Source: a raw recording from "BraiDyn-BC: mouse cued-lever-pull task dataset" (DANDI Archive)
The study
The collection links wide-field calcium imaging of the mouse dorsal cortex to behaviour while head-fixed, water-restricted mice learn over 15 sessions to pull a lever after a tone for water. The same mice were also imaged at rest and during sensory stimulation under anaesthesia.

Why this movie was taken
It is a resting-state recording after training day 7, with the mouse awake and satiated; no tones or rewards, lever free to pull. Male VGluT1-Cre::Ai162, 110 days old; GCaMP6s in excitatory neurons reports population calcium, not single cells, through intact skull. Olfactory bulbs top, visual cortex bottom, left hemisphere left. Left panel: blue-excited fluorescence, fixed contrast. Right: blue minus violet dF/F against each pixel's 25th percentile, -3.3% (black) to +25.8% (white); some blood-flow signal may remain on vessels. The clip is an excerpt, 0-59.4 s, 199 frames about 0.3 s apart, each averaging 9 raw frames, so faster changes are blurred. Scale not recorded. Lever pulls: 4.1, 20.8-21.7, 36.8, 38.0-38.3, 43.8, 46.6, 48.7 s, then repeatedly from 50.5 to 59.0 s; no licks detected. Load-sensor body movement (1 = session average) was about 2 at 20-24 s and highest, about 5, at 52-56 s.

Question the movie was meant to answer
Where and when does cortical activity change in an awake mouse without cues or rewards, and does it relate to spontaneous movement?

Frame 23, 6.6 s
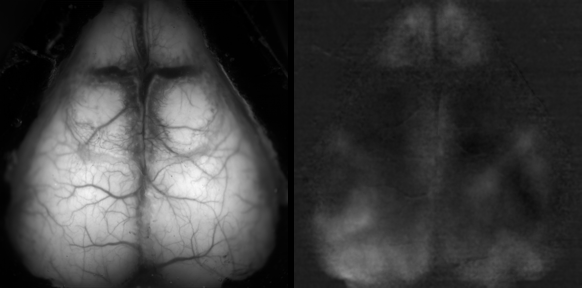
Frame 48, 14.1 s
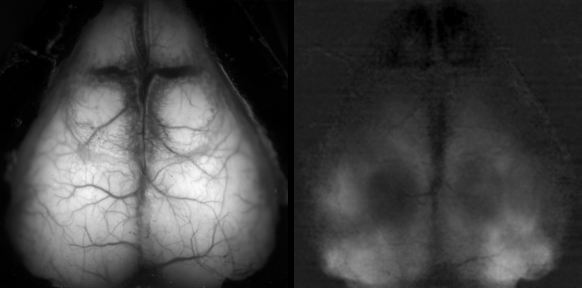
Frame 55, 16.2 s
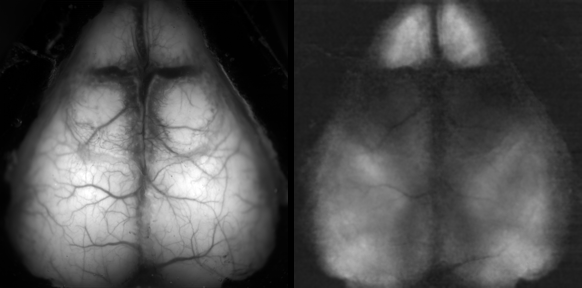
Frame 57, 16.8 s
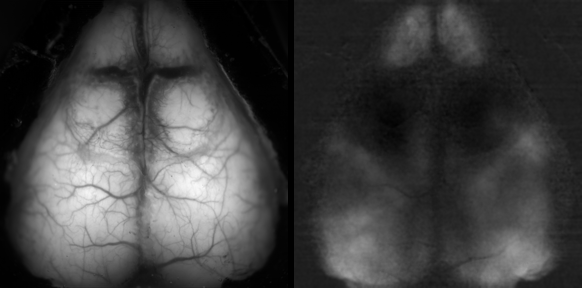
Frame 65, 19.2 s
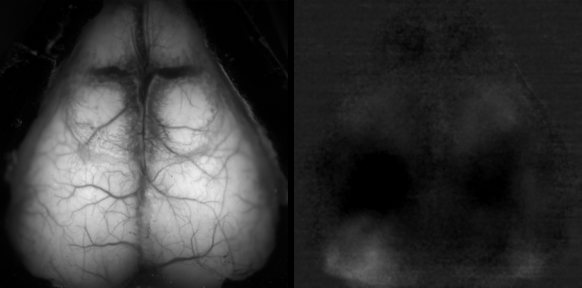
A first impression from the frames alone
Olfactory bulbs brighten together with, and often slightly after, each broad somatosensory response. Frames: both bulbs brighten at about 4.8, 16.2, 21.9-22.5, 28.8, 37.2, 39.0 and 44.4-45.3 s and throughout the final bout. They often peak after limb-trunk cortex and can be strong when the sinus signal is weak or absent (16.2, 37.2 s), so they are not a copy of the midline artefact. Established: VGluT1 mitral and tufted cells can carry GCaMP, and arousal and movement often come with faster sniffing. Inference: movement may recruit sniffing or centrifugal drive to the bulb even without an odour cue. The caution is the large drop at 58.5-58.8 s, which is faster than GCaMP6s normally decays, so blood or displacement must contribute.

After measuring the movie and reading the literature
Smell centre brightens when a resting mouse moves
In six one-minute clips from four head-fixed mice, both olfactory bulbs brightened when the mouse moved, together with or a fraction of a second after the body-sensing cortex; the mice may have sniffed harder at those moments, but breathing was not recorded.

What is missing comes first. The cause would need a breathing trace, raw violet frames, a calcium-insensitive control and a full-rate load trace; none was available. Sniffing is therefore inferred, not seen.

What is seen: both bulbs brighten together (r=0.98) by 7-18% at the listed times and through the final bout. They covary with limb/trunk cortex (r=0.88, null 0.09) and with the load sensor (0.87, null 0.17), also before the final bout (0.81, 0.83). Across six clips and four mice, 51 of 52 limb events during movement carry a bulb rise of at least 4%, but shifted traces give 44.4, so the better test is mean rise, above chance in 5 of 6 clips. Quiet limb events show no excess: 22 of 28, chance 22.2, mostly from one clip. 'Each broad somatosensory response' is too wide; 'movement-linked responses' fits.

Evidence against a specific movement signal: once limb cortex is removed, bulb and load are almost unrelated in 5 of 6 clips (-0.06 to 0.22); only mouse VG1-GC#99 keeps 0.74. In one task clip bulb and load are not significantly related at all (0.22, null 0.28). A shared arousal drive would do.

The bulb is later in all six clips (0.09-0.42 s), but this is about one frame, the derivative lag is zero in three, and indicator kinetics may differ, so it gives no causal order.

Could processing have produced it? Averaging nine frames cannot create 18% changes but hides sniff-locking and blurs the lag. The excerpt is one minute and includes an unusually strong bout. One-photon imaging sums depth, so cell bodies, dendrites and axons are not separable. Subtraction is not the source: blue alone shows the rise, and implied violet is nearly flat in bright bulb pixels. In the dimmer bulbs of the other clips the violet check fails because dim pixels are damped. Shift predicts about 0.1%. The fall at 58.5 s has the same time constant (0.72 s) as other falls (0.67-0.81), so the first reader's caution is not supported.

In print, whole-bulb mitral/tufted fluorescence rises with sniff bursts in clean air (PMC3610170), wide-field bulb signals decode paw position (PMC7179949), and the source paper reports bulb traces that match pupil dilation in a task session. What remains is the joint rest-state timing, a minor addition. A posteromedial zone lagging in the long bout lost interest when similar residuals appeared in all other clips.

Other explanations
1. Blood volume/oxygenation. Against: in bright bulb pixels implied violet is nearly flat or slightly positive while blue rises 10-18%. Not settled for the other clips: their bulbs are dimmer and implied violet correlates with the bulb signal (r 0.41-0.94), which dim-pixel damping can produce. Main cause: 5%.

2. Displacement or illumination change. Against: about 0.1% predicted. For: bulb dy correlates with the signal (r=0.86), and the dark background brightens 2-4% in blue with movement. Both are too small. Main cause: 3%.

3. Scattered cortical light. Against: bulb dF/F exceeds nearby frontal cortex, and quiet LT events bring no more than chance. For: cortical components predict 68-84% of bulb variance in the main clip (cross-validated), which a shared drive also predicts. 2%.

4. Central arousal or feedback drive without a sniff change. Not excluded; AON axons are state-modulated. About 25% as main cause; can coexist with sniffing.

5. Lag from indicator kinetics or frame averaging. Not excluded: derivative lag is 0 in 3 of 6 clips. No causal order should be read from it.

6. 'Drop at 58.5 s too fast for GCaMP6s'. Rejected: the baseline is the 25th percentile, so the bulb can sink below zero, and the time constant matches other falls.

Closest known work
NEAREST: PMC3610170 (opened, passages). GCaMP2 in M/T cells, awake head-fixed mice: whole-bulb rises with sniff bursts in clean air, argued not to be hemodynamics or movement. Same: global bulb rises without odour. Differs: sniff measured; no cortex or body movement. Left as new here: only the joint timing with limb cortex and load in rest, which is a minor addition.

PMC7179949, LocaNMF (opened, passages): wide-field bulb components are among the best decoders of paw position, attributed to nose movements. Same: bulb covaries with limb movement. Differs: task decoding, no lag.

PMC12307678, source (opened, passages): OB traces match pupil in a task session.

PMC4080262 (opened, passages): AON axons in the bulb are activated by fast sniffing without odour, more so in wakefulness. Axons only.

PMC7378796 (opened, passages): OSN and M/T sniff-locking without odour, at cycle scale.

PMC13116878 (opened, passages): airflow-responsive glomeruli and a stable basal map.

Abstract only: PMC9671502, cortex-wide activity before self-initiated pulls; PMC4887653, sniffing bound to whisking, nose and head movement.

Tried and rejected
- 'Large quiet limb events bring little or no bulb response', read from the traces of VG1-GC#99: event windows give bulb rises of 2.5-4.5% at 9.9, 12.3, 18.0 and 30.3 s, and 11 of 15 quiet events reach 4%. Narrowed to 'no more than chance'. Extending it to all mice was dropped: only that clip has many quiet events, and bulb-load given LT is near zero in the others.
- Hit counts as evidence: the 4% threshold is met by chance in 68-95% of windows, so mean rise against a shifted null is used instead.
- Lick suppression of the bulb in rec_16130700: -1.0%, p=0.21.
- Positive implied violet in dim bulbs as blood: confounded with dim-pixel damping.
- Deep negative dips in clips with a -3.4% floor: display clipping (inference).
- 58.5 s drop as non-neural.
- Posteromedial zone as a special event: similar residuals in other clips.

